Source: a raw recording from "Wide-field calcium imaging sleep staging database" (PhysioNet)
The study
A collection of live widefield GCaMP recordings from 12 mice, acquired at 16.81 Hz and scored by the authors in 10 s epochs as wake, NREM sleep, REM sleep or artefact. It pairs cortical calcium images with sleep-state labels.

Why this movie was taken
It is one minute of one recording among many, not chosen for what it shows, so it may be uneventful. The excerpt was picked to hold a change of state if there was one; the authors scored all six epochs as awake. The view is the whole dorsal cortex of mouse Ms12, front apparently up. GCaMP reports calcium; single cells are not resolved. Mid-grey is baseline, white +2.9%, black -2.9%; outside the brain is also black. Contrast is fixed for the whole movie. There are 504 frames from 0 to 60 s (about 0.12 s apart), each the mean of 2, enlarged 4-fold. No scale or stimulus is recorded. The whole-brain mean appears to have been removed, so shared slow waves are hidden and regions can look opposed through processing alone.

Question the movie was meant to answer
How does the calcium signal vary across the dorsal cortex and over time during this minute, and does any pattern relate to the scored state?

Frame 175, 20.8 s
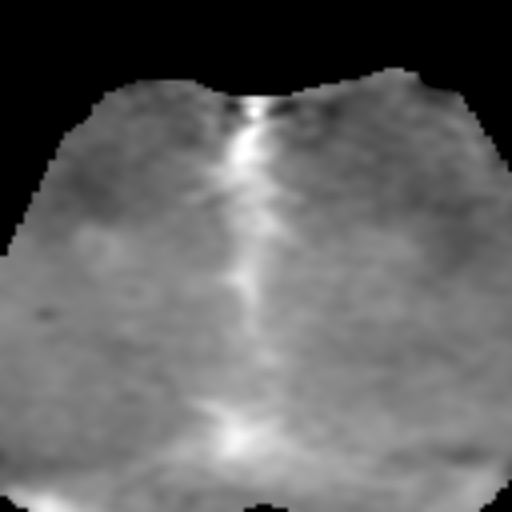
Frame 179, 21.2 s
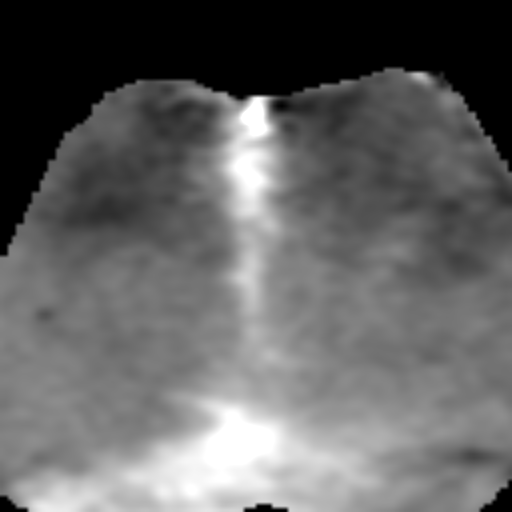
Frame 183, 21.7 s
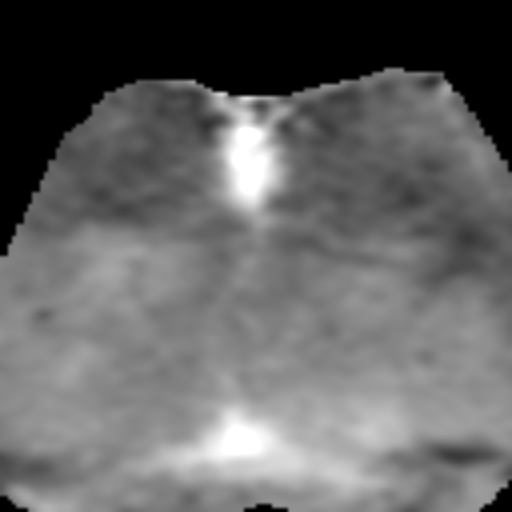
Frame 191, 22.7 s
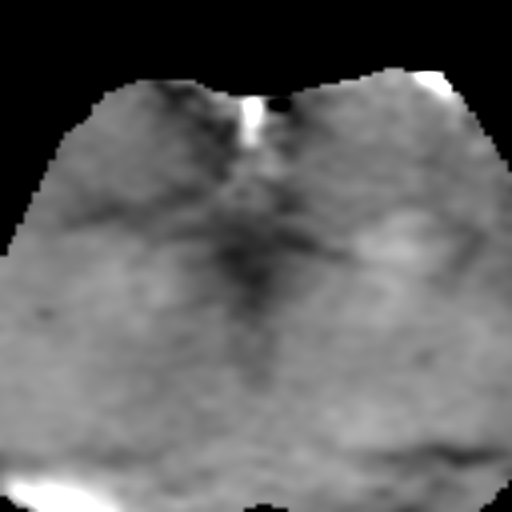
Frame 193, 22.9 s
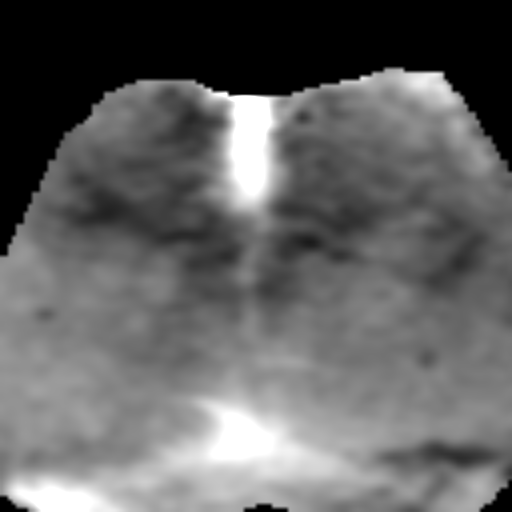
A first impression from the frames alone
Repeated fast surges link the front and back of the midline while frontal cortex falls. Seen: from about 20.6 s the frontal midline and a posterior wedge brighten together in at least four surges and a weaker one at 24.6 s. They rise within about 0.1-0.3 s, while frontal and anterolateral cortex falls by about 1%. My earlier look at two other awake minutes of this mouse found similar events. Inference: the rise is too fast for blood filling. A movement that shifts or squeezes the sinuses fits the sharp sides and edge changes, but the roughly 0.7 s decay after 22.9 s also suits GCaMP in medial frontal and retrosplenial neurons. A stereotyped event this large could bias sleep scoring or connectivity maps if it goes unrecognised.

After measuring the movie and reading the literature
Midline flashes follow large veins, probably not neurons
In one awake mouse, the front and back of the brain's midline brightened together in seven short bouts over four one-minute films, but the bright shape looks like the large veins over the brain and also flickers in quiet periods, so it is more likely a vein or movement signal than nerve cells firing together.

What cannot be tested comes first. There is no reflectance channel, GFP control, video, EMG or unprocessed frame here, so the cause of these flashes is inferred, not shown.

The observation is real. From 20.6 s, in a minute scored awake, the front of the midline and a posterior wedge brighten together four times in about three seconds, to at least 2.2-2.8%, while frontal and anterolateral cortex falls. Regions beside the midline show no such events. The 24.6 s rise is mainly frontal. Across four Ms12 minutes there are seven bouts, five with several peaks. Ms9 shows no bright surge above 1% and Ms10 none, so this is a feature of one mouse of three. The frontal fall reaches 0.7% in four of seven bouts.

I think the source is mainly the venous sinuses, at about 80%. Subtracting troughs from peaks leaves a narrow midline strip, a posterior triangle and wings along the back edge, the layout of the sagittal sinus and its outflow, as judged by shape. Peak maps in all seven bouts resemble it, and two fast components from quiet time rebuild 81-83% of it in three Ms12 minutes and 70% in Ms9, against 5-9% for a shifted map. In the fourth Ms12 minute it is the third component. In Ms9 the viewed events draw it dark, with a vessel-like branch. The decay offered as fitting GCaMP is a plateau that speeds up as it falls.

Several results go against a simple account. The middle of the midline goes its own way, falling to -1.65% while both ends surge, and averages below zero in four of seven bouts. Front and back separate in one minute. One brief bout falls as an indicator might. Ms10 lacks the map. So a neuronal share remains possible, about 10% as the main cause.

Mechanism is open. A sideways slide alone would give opposite signs on the two sides; all four surges are positive with negatives on both sides. Yet a blemish shifts about 0.4 pixel during the bout, which hints at some motion. Two-frame averaging limits timing to 0.12 s, clipping hides true peaks, and removal of the brain mean adds a small part of the frontal fall. None of these draws the sinus shape, though an imperfect blood correction could.

The nearest paper opened reports early haemoglobin loss in large midline veins at locomotion onset; GFP mice show apparent signals at locomotion. What is left is a description of repeated pulses in one animal, and a reason to mask the sinuses before mapping connectivity.

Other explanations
(a) Synchronous GCaMP activity in medial frontal and retrosplenial cortex: about 10% as main cause, and a smaller neuronal share cannot be excluded. For: both ends rise without the middle in later surges, front and back can decouple, and fc6 f285 decays like an indicator. Against: sinus-like narrow map present in quiet time in all 4 Ms12 minutes, opposite sign in Ms9 events; the claimed 0.7 s decay after 22.9 s is a plateau that then accelerates (front 2.80, 2.59, 2.43, 2.46, 1.76, 1.77, 1.51, 1.03, -0.40).
(b) Simple sideways slide: about 5% alone. Against: positive centre with negatives on both sides in 4 of 4 surges. For some motion: a dark blemish shifts about 0.4 px during the bout (x 10.88, n=3 blocks, against 10.49 +/- 0.12, n=8) and returns to 10.28, though changing background could bias that.
(c) Processing alone: mean removal gives only 0.00-0.16% of the brain mean by bout and cannot draw the midline map. The authors' unseen haemodynamic correction could leave or invert residuals over the sinus; not testable, about 5% as sole cause.
(d) 'Too fast for blood filling' does not exclude blood: passive pressure displacement may be fast (inference), and early venous haemoglobin falls at locomotion are published, but their reported responses are averages over seconds, not shown at 0.1 s.

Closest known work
Nearest, PMC11931294 (opened, passages read): awake mice, early fast haemoglobin decrease in large veins draining to the sagittal sinus and in meningeal veins at locomotion onset. Same: early, large midline veins, behaviour-linked; less haemoglobin should brighten fluorescence. Differs: spectroscopy over barrel cortex, running measured, onset averages, no front-and-back sinus map and no repeated sub-second pulses.
PMC12119086 (opened, passages read): about 1% apparent GFP rise at locomotion onset in two-photon, similar size in widefield; sagittal sinus suspected in anterior cingulate; brain motion discussed.
PMC4181491 (opened, abstract): most dural vessels constrict during locomotion (peak -11.2%).
PMC8608657 (opened, passages read): widefield protocol that removes vessel-related haemodynamic components by ICA.
Not opened: PMC4764666 (unavailable); the Garborg abdomen-brain preprint (seen only in a reference list).
Left as new: only the description of repeated front-and-back pulses in one mouse.

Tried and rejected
Paired duplicate frames: rejected (odd and even differences equal). Off-midline and shifted-template controls: no match. Fixed order of front and back: rejected; the back leads by a frame in the main bout, while the front leads or is level by the threshold measure in the other six. Sideways slide alone: rejected on profile, but the blemish shift leaves some motion. Decay as evidence for GCaMP: fails for the 22.9 s decline, passes for fc6 f285. Mean removal as full cause of the frontal fall: insufficient on a lower-bound estimate. A roughly 3 Hz peak in the template spectrum is one of many peaks and I no longer rely on it. One script failed on array length and was rerun. The surge map comes from the main bout, so its fit there is circular.

